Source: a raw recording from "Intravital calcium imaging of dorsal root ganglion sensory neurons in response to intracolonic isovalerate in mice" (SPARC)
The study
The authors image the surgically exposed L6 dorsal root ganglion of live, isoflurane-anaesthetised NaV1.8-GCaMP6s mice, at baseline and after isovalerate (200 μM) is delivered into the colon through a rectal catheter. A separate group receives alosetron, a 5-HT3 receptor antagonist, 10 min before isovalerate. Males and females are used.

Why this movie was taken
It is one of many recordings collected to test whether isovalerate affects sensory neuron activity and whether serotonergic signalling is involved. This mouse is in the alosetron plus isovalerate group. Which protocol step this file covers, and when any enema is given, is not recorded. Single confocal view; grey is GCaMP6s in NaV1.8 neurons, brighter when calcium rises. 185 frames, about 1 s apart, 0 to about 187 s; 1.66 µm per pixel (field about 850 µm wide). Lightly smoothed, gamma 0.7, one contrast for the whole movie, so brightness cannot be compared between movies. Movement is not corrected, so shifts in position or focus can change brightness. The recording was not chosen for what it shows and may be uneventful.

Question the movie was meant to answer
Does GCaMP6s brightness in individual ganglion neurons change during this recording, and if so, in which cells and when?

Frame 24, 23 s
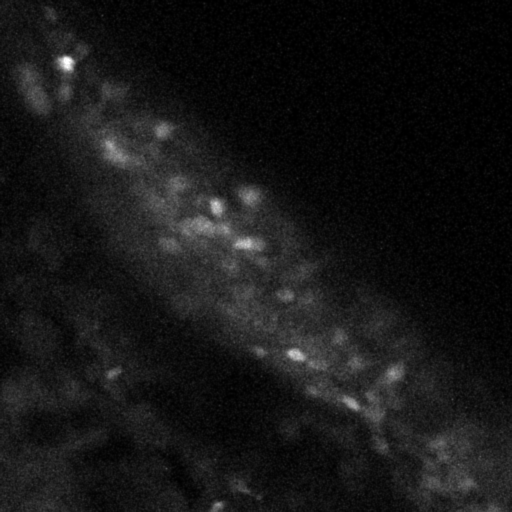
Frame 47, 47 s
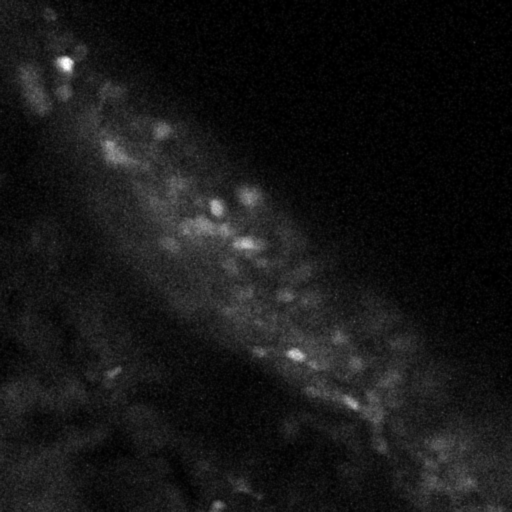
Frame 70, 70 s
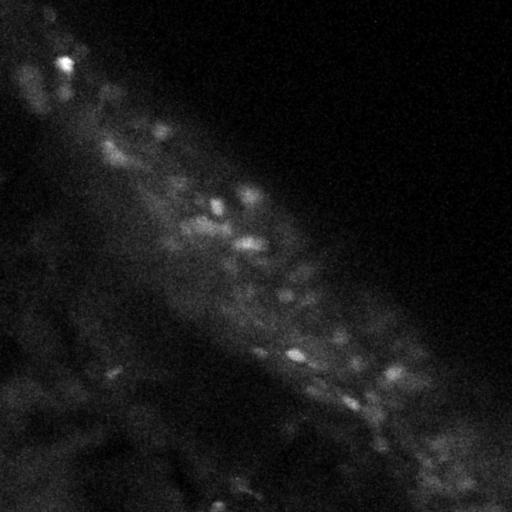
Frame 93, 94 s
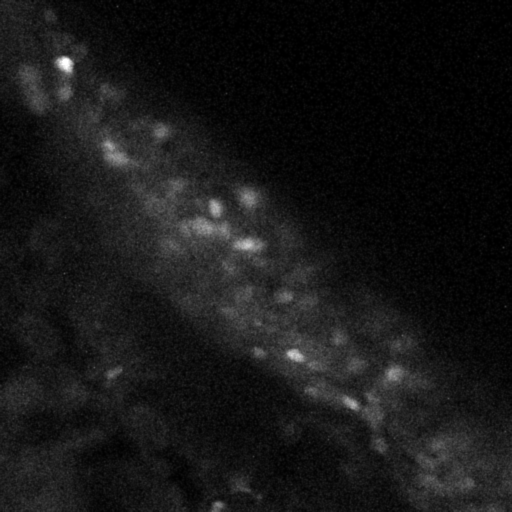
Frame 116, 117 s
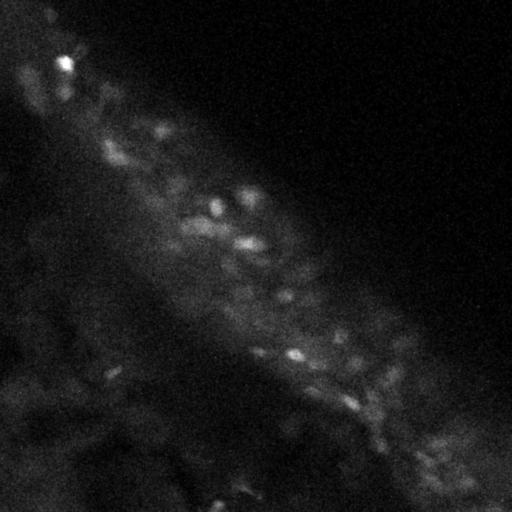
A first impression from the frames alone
Loose volley: four neurons at one end start within about 4 s, others follow elsewhere. Seen: one soma rises about fivefold from 70 to 74 s and is near baseline by about 85 s; a second more than triples and stays raised; a third peaks near 75 and 86 s; a cluster cell peaks near 75 s; another cluster cell and three mid-ganglion cells brighten at about 80 to 90 s. Most neighbours hold steady. Known: GCaMP6s rises quickly and falls over seconds after spike bursts. Inference: staggered onsets, different decays and steady neighbours fit recruitment of afferents by a shared peripheral event (visceral contraction, catheter, posture) better than one movement. Local coupling through glia is possible but less likely in uninjured tissue. It is the densest activity in the recording and happens once.

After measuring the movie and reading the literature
Four neighbouring nerve cells fire within seconds
About 70 seconds into this recording four sensory nerve cells at one end of a ganglion light up within about four seconds and a few others follow; three of five other recordings were also busiest at about that time, which hints at, but does not prove, a shared trigger such as the enema.

What could not be tested comes first: no delivery time, vehicle enema, colonic pressure or calcium-insensitive channel is available, so the trigger is inferred.

The volley itself is real. All four named somata at one end of the ganglion leave a flat baseline at frames 69-72 and peak at 73-75, rising 5.3-, 3.6-, 4.2- and 1.7-fold. One falls back in about 10 s, one stays raised for half a minute, one peaks twice, one is brief. Over the next 15 s two more cells at that end and three mid-ganglion cells brighten. Twenty-one nearby somata that did not respond hold steady (median ratio 0.98), sharpness does not change, and shifting or blurring the earlier image cannot reproduce the rises. Traces come from single frames of one plane, so no projection or averaging made them.

Is it more than coincidence? Over 20 frames, 7-8 cells start against 4.5-4.8 expected (p = 0.001-0.024). Over 5-6 frames, the scale of the claim, it is not significant (p = 0.15-0.53), though one of the four cells escaped the detector. Adjacency is also weak evidence: with positions permuted p is 0.055-0.69, because active cells gather at that end.

Other recordings give a lead, not proof. Three of five are busiest at frames 61-90; two are not. Only one, the same mouse's Image3, has its strongest significant burst at this time (5 cells, frames 65-69, p<0.003). Pooled without this movie, the densest 20-frame window starts at 68 (p = 0.023), but movies share mice, the window was chosen afterwards, and the one movie opened as a prediction agrees weakly. Image3 uses mostly different cells. A sub-pixel displacement lasts from about 65-70 to 103 s here, like the second cell's raised phase; Image3 lacks it.

The record describes a baseline followed by delivery. Delivery or handling after about a minute is therefore the leading explanation (about 50%), ahead of an unscheduled visceral event or posture change (28%) and chance overlap (16%). The first reader's shared peripheral event is supported in kind; its origin, and chemical against mechanical drive, are untested.

Known anatomy makes an end-weighted response unsurprising: high-threshold colorectal afferents cluster in caudal L6 (PMC6513768). Vessel-driven clustered firing looks similar but was absent in uninjured ganglia (PMC12140901). The probable source paper could not be opened; a review says it counted isovalerate responders by intravital DRG imaging (PMC13257258). This is most likely one instance of what the experiment was built to detect, useful mainly as a prompt to check whether delivery itself recruits neurons.

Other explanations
1. Unscheduled visceral event (colon or bladder contraction) or posture change: about 28%. For: slow displacement, bursts at 123 and 190 in other movies. Against: 3 of 5 others busiest at 61-90, pooled p = 0.023.
2. Chance overlap of independently active neurons: about 16%. For: 5-6-frame clustering not significant, spatial tests weak. Against: 20-frame p of 0.001-0.024.
3. Coupling within the ganglion or vessel-driven clustered firing (PMC12140901): about 5%. For: A, B and the outer-edge cell touch; small tissue displacement. Against: that paper saw none in uninjured ganglia; onsets staggered, decays differ, distant cells join, Image3's burst is dispersed. Surgical injury is not excluded.
4. Motion, focus or display artefact: about 1%. Against: shift and blur simulation, steady neighbours.

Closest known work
Nearest: PMC13257258 (opened at passages; review describing Bayrer et al.): same preparation and stimulus, population responder counts; the passages read give no volley timing or layout. What is left as new is only the within-movie timing and layout of one volley, and a possible common clock time across files. PMC6513768 (opened): ex vivo mouse L6 DRG GCaMP6f; high-threshold muscular colorectal afferents cluster caudally, an ordinary way for one end to respond together; ex vivo, known stimuli, and the caudal end is not marked here. PMC12140901 (opened): adjacent DRG neurons fire together in vivo after nerve injury through vessel movement and Piezo2; not seen in uninjured ganglia. PMC11017743 (opened, passages): detecting spontaneous GCaMP6s activity in vivo in pain models; no volley in the passages read. PMC7991386 (opened, passages): colorectal afferents concentrated in L6 and T13. PMC5106201, PMC6625980, PMC9330736 (abstracts only): in vivo DRG imaging.

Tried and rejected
Motion, focus or display artefact; splices and repeated frames. Tight 5-6-frame synchrony as exceptional: not supported. Local clustering beyond where active cells lie: not established. Same ensemble in this mouse's Image3: not supported as far as alignment allows (offset -48,-48 px, r = 0.41); A, B, C at or below the 50-75th percentile of random positions, D and F slightly above the 75th, outer-edge cell and one mid-ganglion cell shared; of 7 Image3 burst positions checked back, 2 respond here; focal depth may differ. Some Image3 traces clip at 255, so its amplitudes are lower bounds. A check failed part-way, a check gave no output; both were rerun.

